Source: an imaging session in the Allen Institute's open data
# A motor cortex neuron that kept going until the water came

For fourteen minutes, one neuron in a mouse's motor cortex controlled a water spout. After six minutes the cell was answering the start of almost every trial with a burst of activity. The experimenter then made the task harder five times, until a given spout speed took nine times as much signal. The neuron kept up, and it did so without ever-taller bursts. Its burst stretched into a plateau that began at the cue and ended when the water arrived.

Two neighbours changed at other moments. One switched on abruptly, fifteen trials before performance became reliable. The other, the neuron's closest companion at rest, sat out most of the task and came back only near the end. Then, from one trial to the next, the plateaus stopped, although the neuron could still produce a full-sized burst.

## The circuit and the task

In layer 2/3 of motor cortex, interconnected excitatory neurons combine sensory and other long-range input and pass the result to deeper output layers. In ordinary motor learning nobody knows which of these cells matter for success. A brain–computer interface settles that by making reward depend on one chosen cell, the conditioned neuron.

Other work with this task has shown that mice raise that neuron's activity within minutes, that most surrounding cells change little, and that local connections change most among cells active before a trial starts (Daie and colleagues, 2026, bioRxiv preprint). Everything measured below comes from one session in one four-month-old female mouse.

Fourteen cells were followed 160 µm below the surface of primary motor cortex, in a newly chosen field of view about 0.7 mm across. A "neighbour" is any other cell in that field. The mouse's excitatory neurons carried the calcium indicator jGCaMP8s. Activity is given as ΔF/F, the percentage rise in fluorescence over a cell's baseline. A cell counts as "active" above 60%, and a "burst" is such a calcium event, since single spikes were not resolved.

After five and a half minutes of rest came 87 trials. On each, the spout withdrew and a sound cue followed. Whenever the conditioned neuron's fluorescence passed a fixed threshold, the spout stepped closer, faster for a brighter signal, up to a top speed. If it came within reach in ten seconds, a lick released water. The next trial began only after the neuron had gone quiet. "Demand" here means how much signal above threshold a given spout speed required. It stayed at its starting value for about 37 trials, then rose to 1.9, 3.4, 4.8, 6.3 and finally 9.2 times that value.

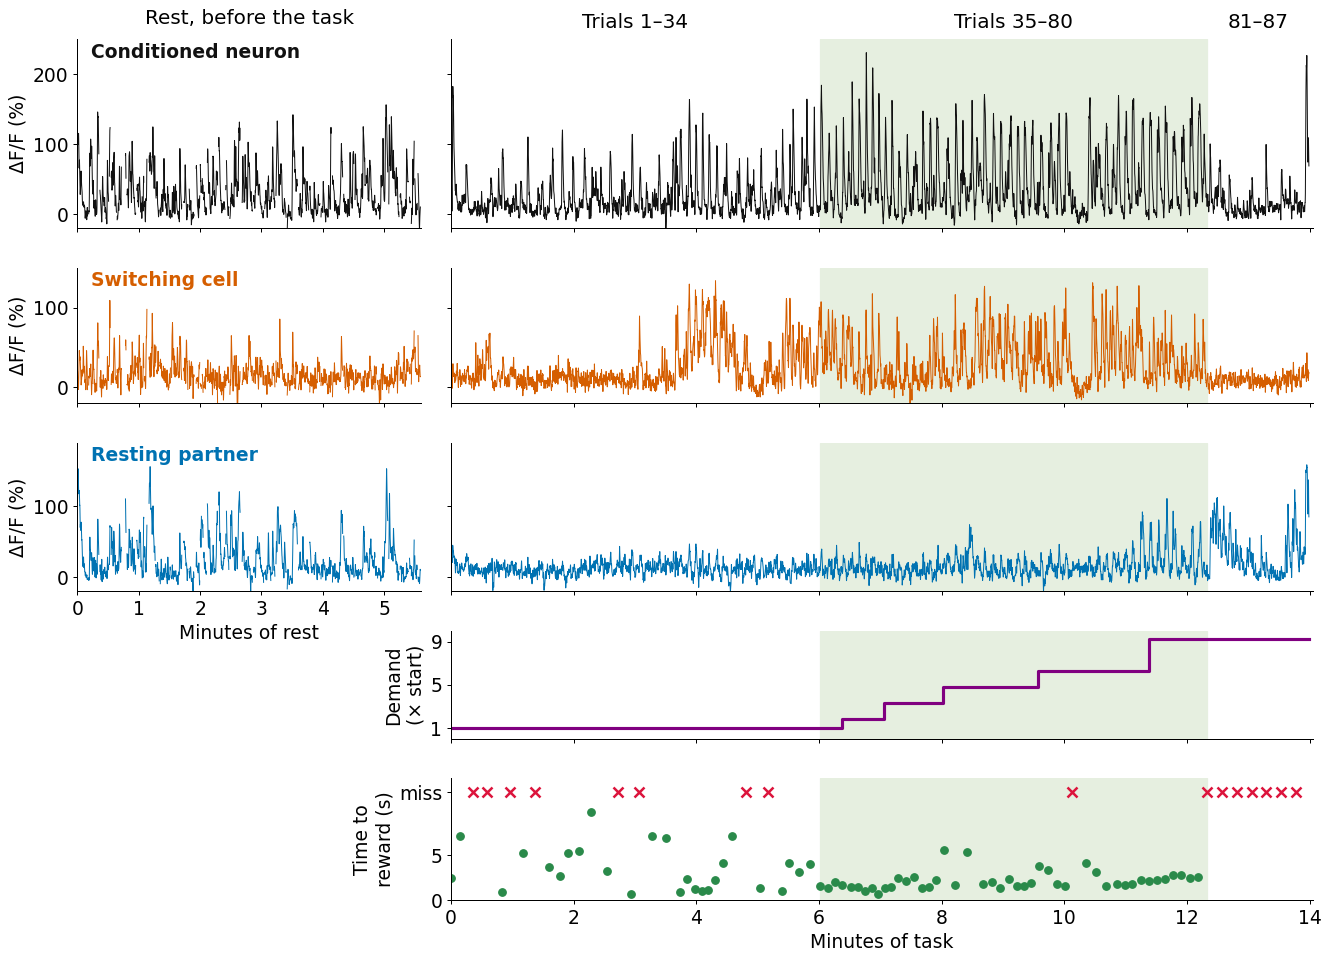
The traces show the conditioned neuron and the two neighbours, called here the switching cell and the resting partner. The task falls into three periods. The mouse earned water on 26 of the first 34 trials, on 45 of the next 46 (shaded), and on none of the last seven, the final one of which was cut short.

## 1. Bursts the neuron already made became tied to the cue

The conditioned neuron was busy before the task began. It made 9.3 bursts a minute at rest, 6.1 in the first 34 trials and 8.9 in the skilled period. Its resting activity, matched for brightness and played through the easiest setting, would have delivered the spout in time on 94% of attempts. Early success therefore needed no skill, and skilled performance needed no more bursts than the cell made at rest.

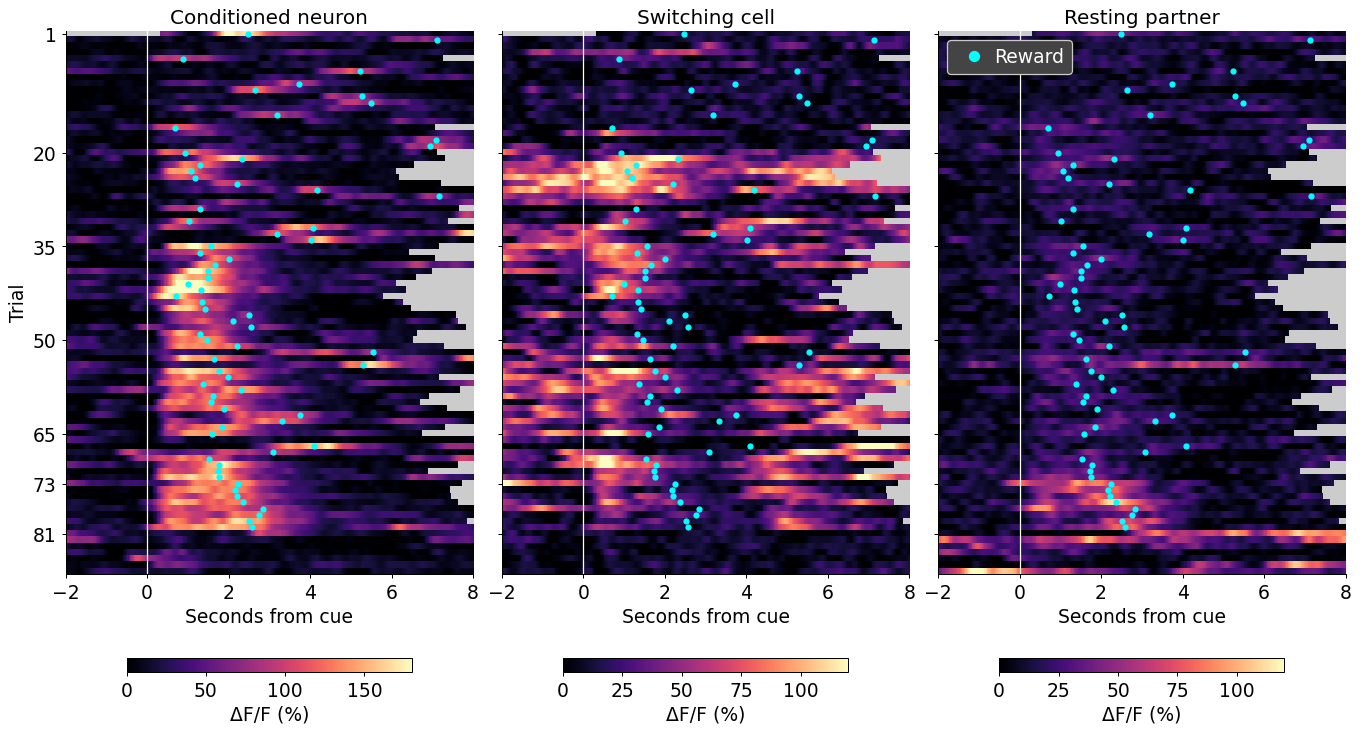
Each row is a trial, with grey marking times before imaging or after the next trial had begun. What changed was when the bursts came, and how large they were. The neuron was active within one second of the cue on 12 of the first 34 trials. That already beat the 14% expected from other moments when the cell had been quiet, so some link to the cue existed early. A short run of prompt bursts appeared around trials 20 to 24 and faded. From trial 35 the pattern held: 38 of 46 trials had a prompt burst, against 32% expected by chance in that busier period.

These bursts began a median of 0.33 s after the cue. They probably followed the start of the trial and not an internal rhythm. The wait since the previous reward was usually 5 to 6 s, but a prompt burst also came after six of the eight longer waits, which ran up to 11 s. The average rise after the cue tripled, from 28% to 83%. The median time to reward fell from 3.2 to 1.9 s despite the growing demand. The change began only about three trials before the first increase in demand, so the harder task may have helped it stick.

The likely mechanism is that a signal marking trial start gained access to a pattern the circuit could already produce. That signal could be the sound, the feel of the spout withdrawing, or a movement the mouse made in response.

## 2. At high demand the burst grew longer, not taller

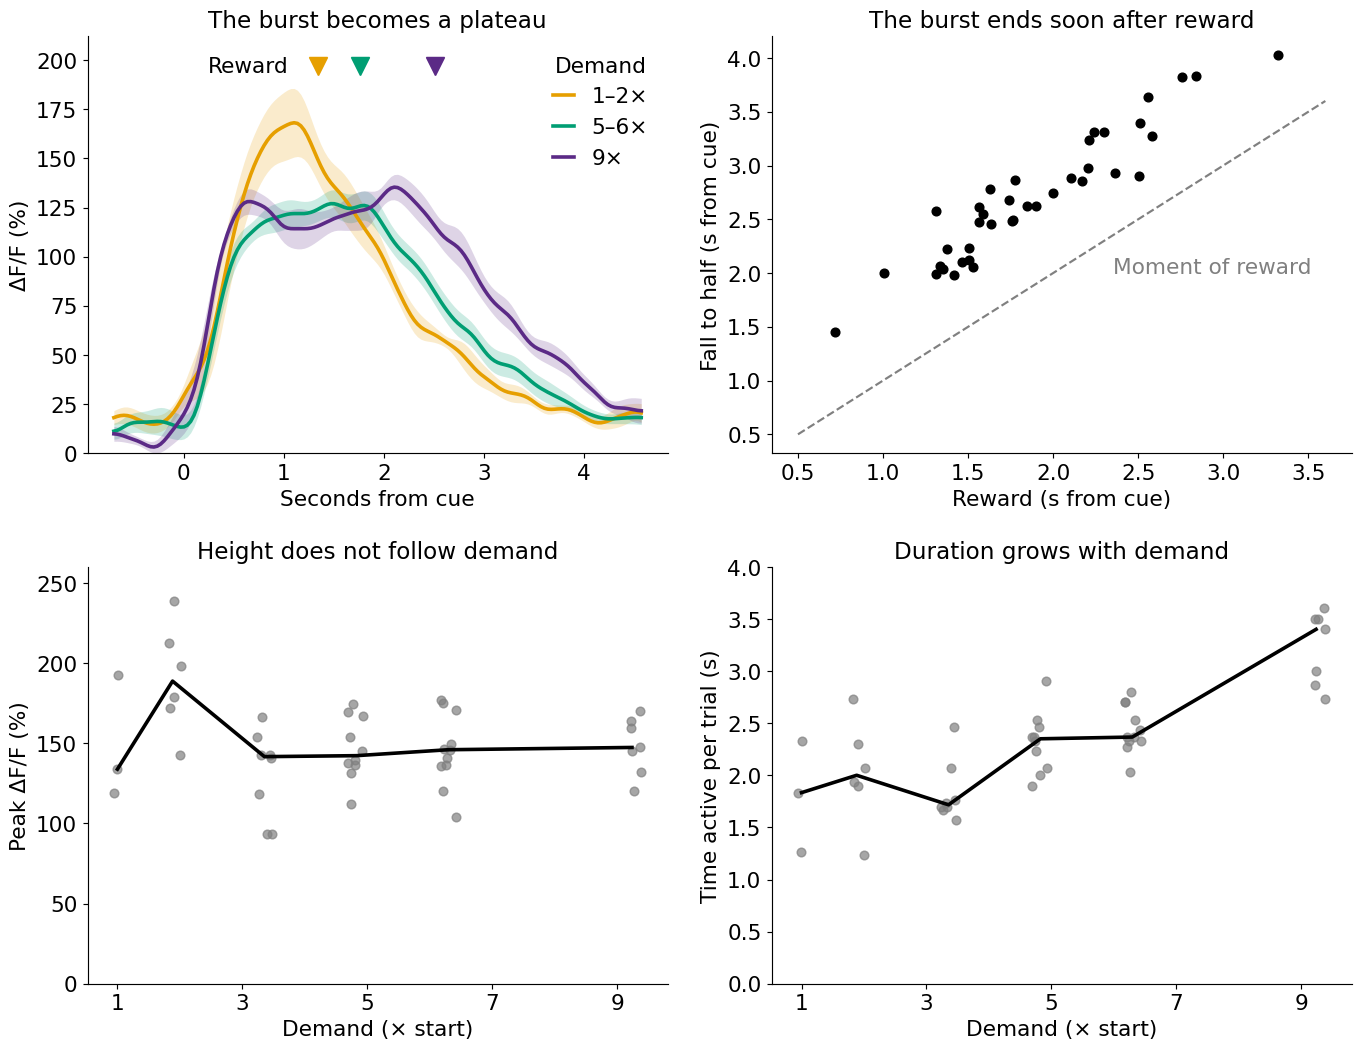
Height did grow at first. The median peak on rewarded trials rose from 112% in the first period to 179% in trials 35 to 43, which span the first increase in demand. It then fell back and stayed put, at 142%, 142%, 146% and 147% over the four hardest settings. Across the skilled period, peak height was unrelated to demand (rank correlation −0.11, 45 trials).

Over those same four settings, the time the neuron spent active on each trial doubled from 1.7 to 3.4 s. Its rank correlation with demand across the skilled period was 0.72. At the hardest setting the average response reached its plateau in about half a second and held it for roughly two more.

Two things helped a doubling meet a ninefold demand. The earlier bursts had strength to spare: at easy settings they drove the spout at its top speed, and any excess was wasted. The image was also slowly brightening. Over the four hardest settings the neuron's baseline rose by about 18% (the other cells' by 8%), so a plateau of the same relative height stood about 50% further above the fixed threshold.

Even so, the plateaus went beyond what the cell usually did. Played through the hardest setting, activity from the first 34 trials would have succeeded on only 4 to 12 of them, depending on how the brightening is allowed for. Resting activity at matched brightness would have brought the spout within the ten seconds on about half of attempts, but within three seconds on only 5 to 8%. The neuron beat three seconds on seven successive trials.

The indicator jGCaMP8s is known to saturate at relatively low spike counts (Zhang and colleagues, 2023, Nature), so a flat peak could hide some rise in firing. A hard ceiling is not the explanation, however, because this cell reached more than 230% both before and after the plateaus. More probably it was driven to about the same level each time, and the drive lasted longer.

## 3. The arrival of reward appears to end the plateau

A longer burst could be a newly learned duration, or it could be the same command left on until it works. The endings favour the second reading. On the 38 prompt trials of the skilled period, the signal fell to half its pre-reward level 0.77 s after the water, and always between 0.4 and 1.3 s. For each second that reward came later, the fall came 1.0 s later. This held even among trials with the same demand.

Part of this link is built in, since the spout cannot arrive unless the neuron stays active. Nor is the delay itself special. It was 0.69 s in the first 34 trials, and resting bursts, timed from when they would have earned water, also faded after about 0.8 s. But more than a third of those resting bursts ran on beyond 1.3 s, which the plateaus never did. It is the regularity of the stop that points to the reward.

The first lick was a slightly poorer marker of the end. As the spout slowed, the tongue began to touch it earlier, about 0.5 s before the water at the hardest setting compared with 0.2 s at the easiest. The plateau carried on through those early licks.

A plausible mechanism is a sustained drive, from recurrent cortical connections or from outside the area, that is withdrawn when the goal is reached. With such a rule the circuit could absorb each rise in demand without learning anything further. This remains an inference. Water, spout arrival and drinking came almost together, and water was never withheld to separate them.

## 4. A neighbour switched on before performance became reliable

The switching cell was active for 3% of the rest period and 1% of the first 18 trials. About two seconds after the reward on trial 19 it came on, and across trials 20 to 80 it was active 22% of the time. Its awakening coincided with the conditioned neuron's first short run of prompt bursts, and came more than two minutes before the lasting improvement.

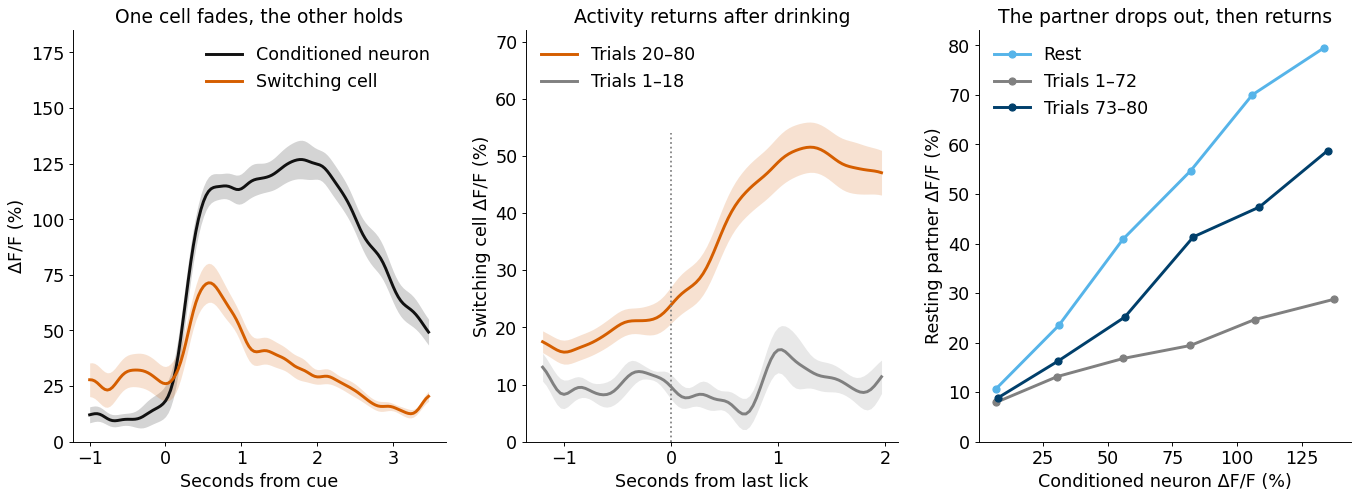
Its timing differed from the conditioned neuron's. Both rose after the cue, the switching cell reaching half height about 0.07 s sooner, a lead too small to trust. On prompt trials at the two hardest settings it then faded from 67% to 36% before the reward, while the conditioned neuron climbed from 110% to 133% (left panel).

The switching cell was quiet during drinking and came back two to three seconds after the water, about when licking stopped, although it followed the last lick only loosely. It rose from 21% to 48% on average, with an increase on 51 of 58 rewarded trials (middle panel). Before the switch it showed no such rebound. It was thus often active between trials, when the conditioned neuron was mostly quiet.

This resembles the cells active before trial start whose connections changed most in the study by Daie and colleagues. It is tempting to think that this one prepared the burst, and the two cells' responses to the cue did vary together from trial to trial (rank correlation 0.47 with the session trend removed). Two observations argue against a simple chain. More activity before the cue did not predict a larger burst, and if anything went with a slightly smaller one. And on trials 44 to 49 it was nearly silent, active 3% of the time, while the conditioned neuron responded promptly on all six. My guess is that it reports a state of readiness or a posture that usually accompanied the burst but was not required for it.

## 5. The neuron's closest partner at rest was left out of the task

At rest, the conditioned neuron and its partner were by far the most tightly linked of the 91 cell pairs, with a correlation of 0.66. The next best was 0.25. They were not one cell measured twice, since their frame-to-frame noise was unrelated and each could be active alone. If learning simply amplified the existing group, the partner should have been the first cell carried along.

Instead it went almost silent. It was active for 13% of the rest period and 0.2% of the first 72 trials, mostly in one bout on trial 54. At rest its signal rose by 0.58 for each unit rise in the conditioned neuron, and in the task by only 0.16 (right panel above). That small remainder still tracked the bursts closely, and could be weak firing or light from surrounding fibres. The drop was there from the first trials, so it came with the task and was not a product of that day's learning.

Around trial 73 the partner returned. Its level in the second before reward rose from 26% on trials 55 to 72 to 61% on trials 73 to 80, while the conditioned neuron's barely changed (123% and 128%). The return began one trial before the final rise in demand, so that step did not trigger it.

The conditioned neuron can thus burst with or without this partner, perhaps because different inputs drive it at different times, or because the partner is held down during the task. At rest, the partner's activity went with small shifts of the brain (correlation 0.45, against 0.25 for the conditioned neuron, both above chance), which usually signal body movement. One guess is that the shared bursts belong to fidgeting, which the mouse suppressed during the task and resumed as it strained or grew restless.

## 6. The other eleven cells took almost no part

The conditioned neuron's response to the cue grew by 55 percentage points between the first and skilled periods. The two named neighbours gained 8 and 9 points, and none of the other eleven changed by more than about 4. This agrees with the sparse changes reported for this task.

Those eleven cells produced about one clear calcium transient a minute each, both before and during skilled performance. They were not reliably quieter than at rest: with the two recordings sampled alike, seven had fewer transients in the skilled period and four had more. Their average signal dipped by 6 points two to three seconds after reward. That dip followed the brain's movement during licking and cannot safely be called inhibition.

Shared background light and movement do not explain the main result. With the signal common to these eleven cells removed, the conditioned neuron's cue response still grew from 21% to 77%. The brain was displaced by only about half a micrometre in the 1.5 s before reward, when the neuron was most active, and by roughly 2 to 3 µm during drinking, when its signal was falling.

## 7. The plateaus stopped in one trial, but the neuron could still fire

On trial 80 the neuron made a full plateau and earned water in 2.6 s. On trial 81 it gave only a brief, late burst, and no plateau followed any of the remaining cues. The demand had not changed for seven trials. The average rise after the cue, 83% in the skilled period, fell to about 13%.

The switching cell stopped at the same time. Its last activity came four seconds after the final reward, before any failure could have discouraged the mouse, and it stayed silent for the remaining 100 s. The resting partner did the opposite and was active 20% of the time, often without the conditioned neuron. The other cells' pooled rate of transients at least doubled, although only six of the eleven increased.

The conditioned neuron was neither exhausted nor out of focus. The experimenter stopped the task eight seconds into the last trial. A second and a half later the neuron began a burst, together with its resting partner, that reached 235%, almost its largest peak of the day. Whether the plateaus would have returned with more trials is unknown.

There had been one earlier lapse. On trial 66, the only miss of the skilled period, both the conditioned neuron and the switching cell stayed silent, and then recovered. Otherwise one trial said little about the next. Successive cue responses in the skilled period were not reliably related (rank correlation 0.14), and in the early period a reward made a prompt burst no more likely than a miss did (7 of 25 trials against 4 of 8).

The probable cause of the collapse is a change in the mouse's state. Licking after each reward had shortened from about 4.0 s in the first dozen trials to 1.3 s at the end, as expected if thirst was waning after 71 rewards. Rising effort and satiety cannot be separated here, because both grew with time. Either way, the cue's hold on this neuron seems to have depended on the animal still working for water.

## What this session suggests

The conditioned neuron behaved like the output of a gated command: started by the cue, held at a roughly fixed level, stopped by success, and perhaps available only while the mouse was engaged. Its neighbours show that steady performance did not rest on a fixed group of cells. One came and went, and another joined late, while the reward kept arriving.

These are fourteen hand-picked cells, and each neighbour's story is a single example. Pupil, eye and limb movements were not available, so the command may well have been an ordinary movement or posture that the mouse learned to hold. Nothing here shows which synapses changed, or whether they lay in motor cortex. The clearest next test would be to delay the water on occasional trials. If reward ends the plateau, the neuron should keep going.

